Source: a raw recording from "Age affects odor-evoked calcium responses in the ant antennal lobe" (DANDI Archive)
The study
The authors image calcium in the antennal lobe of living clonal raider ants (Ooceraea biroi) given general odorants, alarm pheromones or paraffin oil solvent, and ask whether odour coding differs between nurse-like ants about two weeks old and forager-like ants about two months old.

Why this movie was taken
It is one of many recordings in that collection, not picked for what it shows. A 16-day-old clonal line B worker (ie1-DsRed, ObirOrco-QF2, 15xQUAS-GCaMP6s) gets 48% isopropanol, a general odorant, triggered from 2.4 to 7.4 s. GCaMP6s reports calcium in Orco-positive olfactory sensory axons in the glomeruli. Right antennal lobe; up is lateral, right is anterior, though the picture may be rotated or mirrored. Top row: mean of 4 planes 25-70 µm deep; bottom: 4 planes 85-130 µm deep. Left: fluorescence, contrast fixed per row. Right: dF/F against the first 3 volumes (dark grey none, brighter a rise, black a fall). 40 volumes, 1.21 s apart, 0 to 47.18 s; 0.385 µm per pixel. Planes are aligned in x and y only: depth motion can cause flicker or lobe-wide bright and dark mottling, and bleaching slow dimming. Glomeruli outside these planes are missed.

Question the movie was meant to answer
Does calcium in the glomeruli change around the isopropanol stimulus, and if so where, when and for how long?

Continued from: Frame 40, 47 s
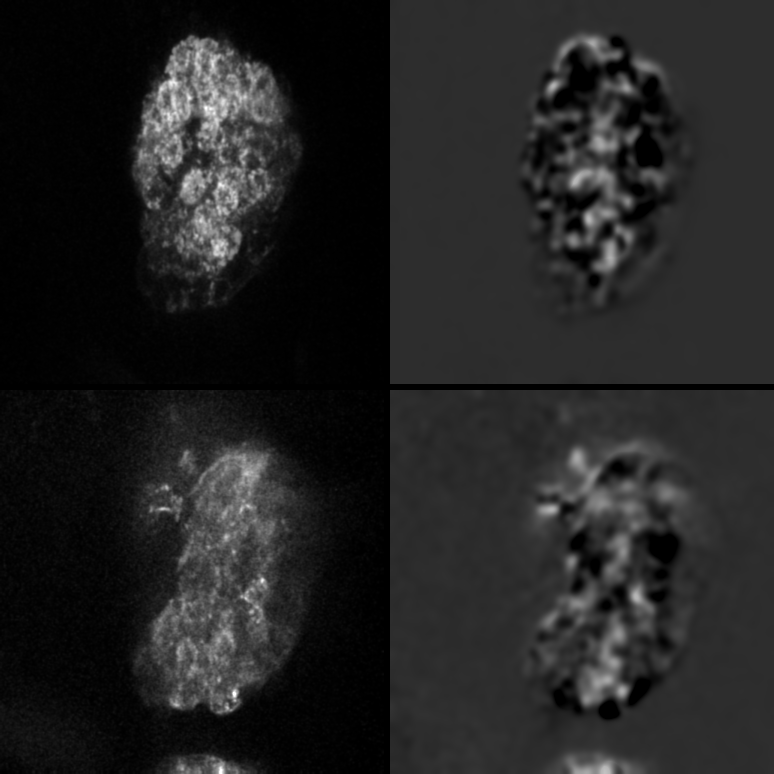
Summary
Olfactory sensory neurons carry odour signals from the antenna to glomeruli in this lobe, where spikes open calcium channels in their terminals and drive transmitter release onto local and projection neurons. GCaMP6s reports the calcium in those sensory terminals, not the later processing. At rest (0 s) dF/F was nearly flat. At about 4 s a few superficial patches were already faintly raised. By 5 s, about 2.4 s after the trigger, calcium had risen through much of the deep lobe, and by 6 s it formed a nearly continuous network around a few weakly responding gaps. It peaked at about 8 to 11 s, averaging about 46% above baseline, after delivery closed at 7.4 s, probably because odour lingered and GCaMP6s decays slowly. From 11 s it declined, leaving separate posterolateral, mid-lobe and medial foci by 21 s, which faded further by 33 s and mostly kept sinking to 45 s. Superficial terminals rose less, by about 16% on average at 7 s, strongest posterolaterally but also laterally, anteriorly and medially, and returned to baseline on average by about 15 s. Gradual tissue displacement increasingly shaped the map, with a lasting step at 28 s, and full recovery was not seen by 47 s.

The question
Mostly answered. Calcium does change around the isopropanol stimulus. Between 0 and 6 s the deep sensory terminals go from flat to broadly raised, and the neighbouring lobe rises too. Onset is clear by about 5 s, with a superficial hint at 4 s, and the deep peak is at 8 to 11 s. The frame at 21 s shows decay into fixed foci and that at 33 s their further fading. The deep excess roughly halves every 11 s from about 13 s, so the response lasts into the thirties of seconds and probably beyond 40 s. The superficial response is weaker and mostly over by 15 s. Companion recordings support odour over airflow or movement: a second isopropanol trial in this ant recruited a similar deep pattern, though later and with a broad superficial rise, and two other young ants also gave broad deep rises, whereas 4-methyl-3-heptanone in this ant gave no broad rise. That pheromone did raise a focus at the same posterolateral superficial position, so that focus is not specific to isopropanol. No solvent trial was available, and averaged planes prevent secure identification of single glomeruli.

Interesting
1. Deep foci outlast their surroundings (21 and 33 s). Their receptors may be more sensitive to residual isopropanol, or they may simply start from higher peaks. Persistence is fairly secure, its cause is not; in flies, intense odour also prolongs sensory firing, and lingering odour and intracellular cascades are not yet separated (PMC4994068). Dilution series, normalised decay rates and antennal recordings with measured odour clearance would help.

2. Recruitment is stronger deep in the lobe than superficially, and a mid-lobe gap rises to only about a third of its neighbours (6 and 21 s). Receptor types may be grouped by depth, and the gap could be a weakly responding glomerulus or an axon-poor core. I am fairly confident of the contrast in this trial, less so of its cause. Unaveraged planes, other odorants and a neuropil stain would help.

3. The superficial rise fades while deep input is still near its peak (11 and 15 s). Local neurons might inhibit those terminals, their receptors might be driven more weakly, or displacement might mask them. Confidence is low, because the second isopropanol trial in this ant gave a longer superficial response. Repeated trials with a calcium-insensitive marker in the same axons, three-dimensional alignment and GABA receptor blockers would test this.

